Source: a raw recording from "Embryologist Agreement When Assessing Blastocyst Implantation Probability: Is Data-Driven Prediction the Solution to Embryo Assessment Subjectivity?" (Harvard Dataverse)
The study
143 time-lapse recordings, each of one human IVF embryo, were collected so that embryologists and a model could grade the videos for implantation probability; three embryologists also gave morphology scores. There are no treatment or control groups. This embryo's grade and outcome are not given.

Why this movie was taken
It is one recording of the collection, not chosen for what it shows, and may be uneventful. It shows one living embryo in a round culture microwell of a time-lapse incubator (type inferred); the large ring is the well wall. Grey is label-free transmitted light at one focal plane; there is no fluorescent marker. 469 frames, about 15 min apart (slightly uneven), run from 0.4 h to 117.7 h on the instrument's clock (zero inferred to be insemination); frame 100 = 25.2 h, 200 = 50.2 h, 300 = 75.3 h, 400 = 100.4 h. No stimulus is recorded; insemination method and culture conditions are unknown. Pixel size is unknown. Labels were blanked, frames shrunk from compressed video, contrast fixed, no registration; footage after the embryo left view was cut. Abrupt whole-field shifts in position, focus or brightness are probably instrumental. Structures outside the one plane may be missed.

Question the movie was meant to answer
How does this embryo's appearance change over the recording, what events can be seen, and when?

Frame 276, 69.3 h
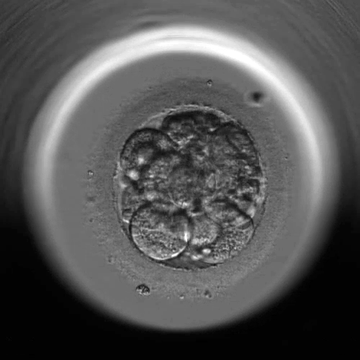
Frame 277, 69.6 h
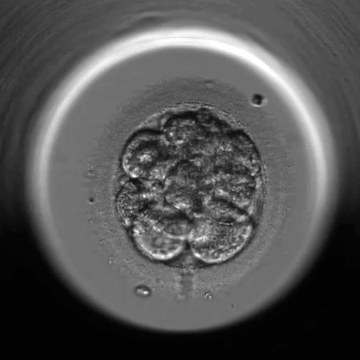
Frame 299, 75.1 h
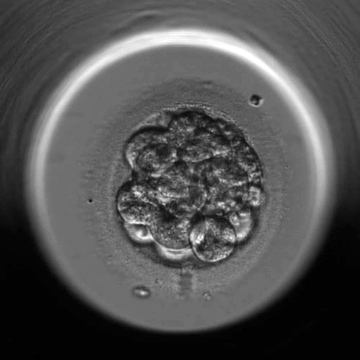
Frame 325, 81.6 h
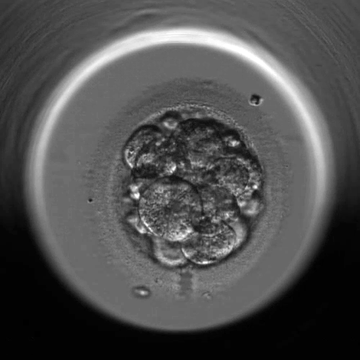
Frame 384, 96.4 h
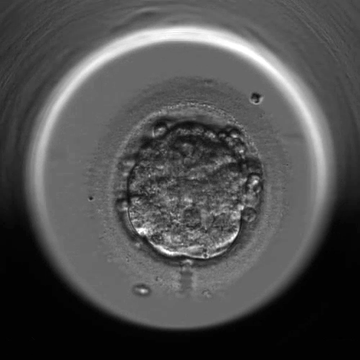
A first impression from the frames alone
A straight zona channel appears in one frame step on day 3 and becomes the hatching exit about 38 h later. Seen: the zona is evenly granular at 69.3 h, and a parallel-sided slot crosses it at 69.6 h and persists. The blastocyst wall enters its inner mouth at about 107 h and has emerged through it by 108.7-109.4 h. The granular zona annulus has not visibly thinned and the outline has barely enlarged. The background records no intervention. Inference: the zona was opened in the laboratory, so hatching timing and shape in this embryo reflect an artificial weak point and not the usual expansion and thinning. Graders or models using expansion or hatching as quality cues could be misled. Focus changed in the same step, so an older slot could have been unmasked.

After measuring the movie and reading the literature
Embryo hatches through a laboratory-cut slot in its shell
In 1 of 4 recordings, a straight slot, almost certainly cut by a clinic laser, appears in a human embryo's shell within one frame step on day 3, and about 38 hours later the blastocyst squeezes out through it while the shell is still thick and little stretched.

Two tests are missing. Other focal planes before 69.3 h are unavailable, and no earlier frame in this movie has the later focus. Clinic records are unavailable too. So the laser and the exact cutting time are inferred; the slot and the exit through it are seen, in 1 of 4 recordings opened.

Up to 69.3 h the lower zona is unbroken and granular. At 69.6 h a straight slot crosses it. Its contrast stays near zero for 276 frames (-1.4 +/- 0.5), drops to -25.8 in one step and holds near -31. Scanning round the zona finds this one place at -34.3, with nothing else below -3.0. An embryo is not known to cut a channel of constant width through its coat in a quarter of an hour.

The shape suggests a laser. The channel is 13 px wide, about 10 um if the egg is about 115 um (inferred). Its walls carry irregular notches 5-9 px apart, as overlapping pulses could leave, though compression may roughen them. It faces a gap between blastomeres, where an operator would aim. The whole field and focus jump in the same step, consistent with dish handling. Debris on the zona did not rotate, so the embryo may have been treated in its well. An older artificial slot unmasked by refocusing remains possible, at about 4%.

At about 107 h the blastocyst presses into the inner mouth. The slot widens from 13 to 24 px in five frames and a bulb comes out at the same place by about 108.5 h. Zona debris had moved apart only 3-5%; the outline had grown roughly 6-8% by eye. The zona beside the slot stayed thick. The embryo becomes a figure-8 with a dark cell mass near the neck.

None of the 3 other movies shows a slot by eye, and their deepest detector scores are -3.6, -10.1 and -8.1, the -10.1 at debris. Their blastocysts swell widely and stretch the zona thin. One has a day-3 jump without a slot.

The biology is known. PMC8931332 describes an about 10 um day-3 laser hole and warns that incompletely expanded embryos may be squeezed out and counted as hatching. PMC5760060 states that after such a hole the zona does not thin and trophectoderm herniates as expansion begins. Day-3 opening is common practice. The record mentions no intervention; the source paper could not be read.

What remains is a data caution: hatching in JBRR_568 should not be read as natural. Its frequency among the 143, and any effect on timing or grading, are untested.

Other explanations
(1) Artificial slot made earlier and unmasked by refocus: about 4%. For: focus changed in the same step and no earlier frame matches the later focus, so the flat trace does not by itself exclude it. Against: the same zona sector was granular and visible throughout frames 1-276, a slot of more than 25 grey levels left a trace no deeper than -4, and the step coincides with a day-3 field jump. It would change the timing, not the artificial origin.
(2) Mechanical or acid opening: about 2%. Less likely to give a narrow, notched, parallel channel (established knowledge; not tested).
(3) Natural defect, sperm track or embryo-made channel: below 1%. Against: width, straight notched walls, one-step onset, no tissue in it for about 37 h.
(4) Compression, splice, resampling or display artefact: below 1%. The main movie keeps every source frame with fixed contrast (record); the slot persists about 150 frames and widens as tissue enters. Compression could roughen the notches, so they are only supporting evidence. Projection and averaging do not apply to single-plane frames; the averaged images I used only confirm what single frames show.
(5) Day-3 blastomere biopsy through the slot: below 5%, within the artificial-opening explanation. The hole looks narrower than the 25-30 um holes in PMC5760060, and no obvious cell loss is seen from 276 to 277, though refocus prevents a count.

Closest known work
Nearest: PMC8931332 (opened, passages read): about 10 um hole made on day 3 with a series of 500-us laser pulses, then herniation through it on day 5-6; the Figure 1A-B caption describes this sequence, and the discussion says embryos not fully expanded may be 'squeezed' out and raise the hatching-blastocyst rate. Same: day, size, exit, grading caution. Differs: no time-lapse course of one embryo in the passages read, no model grading.
PMC5760060 (opened, passages read): 25-30 um day-3 laser hole; 'ZP thinning does not occur, and TE cells herniate out of the ZP opening when the blastocoels begin to expand'; figure-8 blastocysts with trapped ICM. Differs: larger holes.
PMC9444829 (opened, passages read): survey, day-3 assisted hatching common, mostly by laser.
PMC9271933 (opened, passages read): laser opening versus thinning on day 4.
PMC3606362 (abstract only): full-thickness laser holes in mouse morulae.
Left as new: only that this particular public recording shows it without a label.

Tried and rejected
Refocus test: came out partly against my first argument, since no pre-277 frame shares the later focus; the claim that earlier focus changes ruled out an old slot was dropped and that rival raised. Handling jump as cause: GTKY_919 frame 289 has a jump and no slot. Rim registration drifted late and was not used for the slot measure. Slot detector on other movies works on the positive control, but its ring fits their zonas imperfectly. Automatic diameters in other movies were not made; their greater expansion is a visual reading. No open time-lapse paper on embryos after blastomere removal was found. Not possible here: other planes, clinic records, the other 139 recordings.

